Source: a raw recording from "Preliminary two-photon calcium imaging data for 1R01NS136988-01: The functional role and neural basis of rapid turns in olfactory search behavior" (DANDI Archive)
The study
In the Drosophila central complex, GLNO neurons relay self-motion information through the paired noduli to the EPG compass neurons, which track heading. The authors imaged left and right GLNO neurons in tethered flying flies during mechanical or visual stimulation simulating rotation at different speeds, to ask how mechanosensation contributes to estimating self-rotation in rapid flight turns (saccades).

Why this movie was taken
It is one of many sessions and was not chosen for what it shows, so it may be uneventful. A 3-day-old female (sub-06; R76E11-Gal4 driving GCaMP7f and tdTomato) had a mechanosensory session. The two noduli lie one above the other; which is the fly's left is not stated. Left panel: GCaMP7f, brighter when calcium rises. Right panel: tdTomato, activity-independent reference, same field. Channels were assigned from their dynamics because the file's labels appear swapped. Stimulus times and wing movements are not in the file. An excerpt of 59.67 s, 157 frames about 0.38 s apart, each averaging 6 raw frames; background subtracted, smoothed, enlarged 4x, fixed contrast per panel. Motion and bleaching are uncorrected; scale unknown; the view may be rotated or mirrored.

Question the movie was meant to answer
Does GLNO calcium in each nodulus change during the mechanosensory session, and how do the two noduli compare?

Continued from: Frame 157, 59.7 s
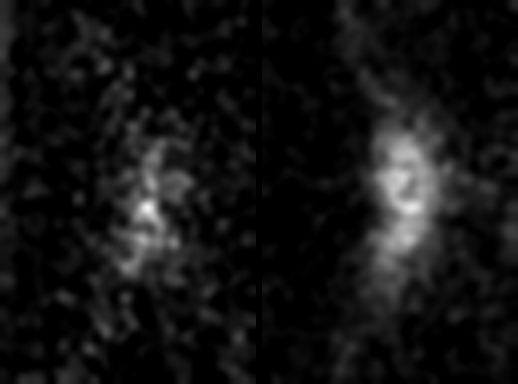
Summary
GLNO neurons carry self-motion signals to the paired noduli. In other work they inhibit the PEN neurons there (PMC6150698), which shift the EPG heading signal during turns, so a left-right difference can report turning. Here GLNO terminals in the two noduli were mostly active in alternation, in episodes of about 0.4 to 3 s. After fading from 0 s, the larger arbor was active at 2.3-4.6 and 6.9-9.6 s and the smaller one at 5.4-6.5, 10.7-11.5, 13.4-13.8 and 15.3-16.4 s. Alternation continued at 17-24 s around a lull in both at 19.9-21.0 s. A quieter spell followed at about 26-29 s, then renewed alternation until about 45 s. From 45.5 to 54.7 s activity was low, apart from short episodes such as the smaller arbor at 47.8 s and the larger at 50.1 s. The larger arbor was then active from 55.1 to 57.0 s and the smaller one from 58.5 to 59.3 s. GCaMP7f varied over 50% around its mean in each arbor against about 12% for tdTomato, so the large changes reflect calcium, probably from firing that starts and stops.

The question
Partly answered. GLNO calcium clearly changes in both noduli, and the two are negatively correlated (r about -0.27). The larger arbor led in about 36% of frames and the smaller in 25%, although tdTomato always favours the larger, so arbor size does not set the ranking. The clearest reversals are at 5.4, 10.7, 15.3, 34.0 and 39.4 s. The noduli are not strict opposites: both can be low, and handovers overlap. Larger-arbor surges look stronger, but unequal labelling, focus and probable leak of GCaMP7f light into the reference prevent comparing response sizes. Without stimulus times, wing movements or side identity, the movie cannot show that mechanical stimulation caused these changes, which turn direction each nodulus prefers, or whether speed matters. Another fly's visual session also alternates, so alternation alone does not point to mechanosensation.

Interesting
1. Some handovers take one frame step (15.3 s), others over a second (about 17 and 34 s). Slow ones could mean graded drive and abrupt ones inhibition, though GCaMP7f kinetics and frame averaging blur this. Confidence is moderate. Test: faster imaging with ramped and stepped rotation, silencing candidate inhibitory inputs.

2. The losing side often keeps calcium while its partner fills, as at 34.8-36.0 s, where the smaller arbor held a reduced level for about a second before shutting off. Clear rises in both arbors at once, at 10.3, 12.2 and 58.1 s, all coincided with brain movement, so a shared drive is not established. Confidence is low. Test: separate the sum and difference of motion-corrected signals and compare them with wingbeat amplitude and flight bouts.

3. Six abrupt brain shifts in the same direction, at 5.0, 10.3, 15.3, 39.0, 41.3 and 58.1 s, each came with or just before a smaller-arbor lead, more often than expected by chance, though several other smaller-arbor leads had no shift. A body movement or turn toward one side might cause both. Confidence is moderate for the association and low for its cause, since motion can mix the arbors. Test: volumetric, motion-corrected imaging with wing and body video, plus calcium-insensitive GFP controls.

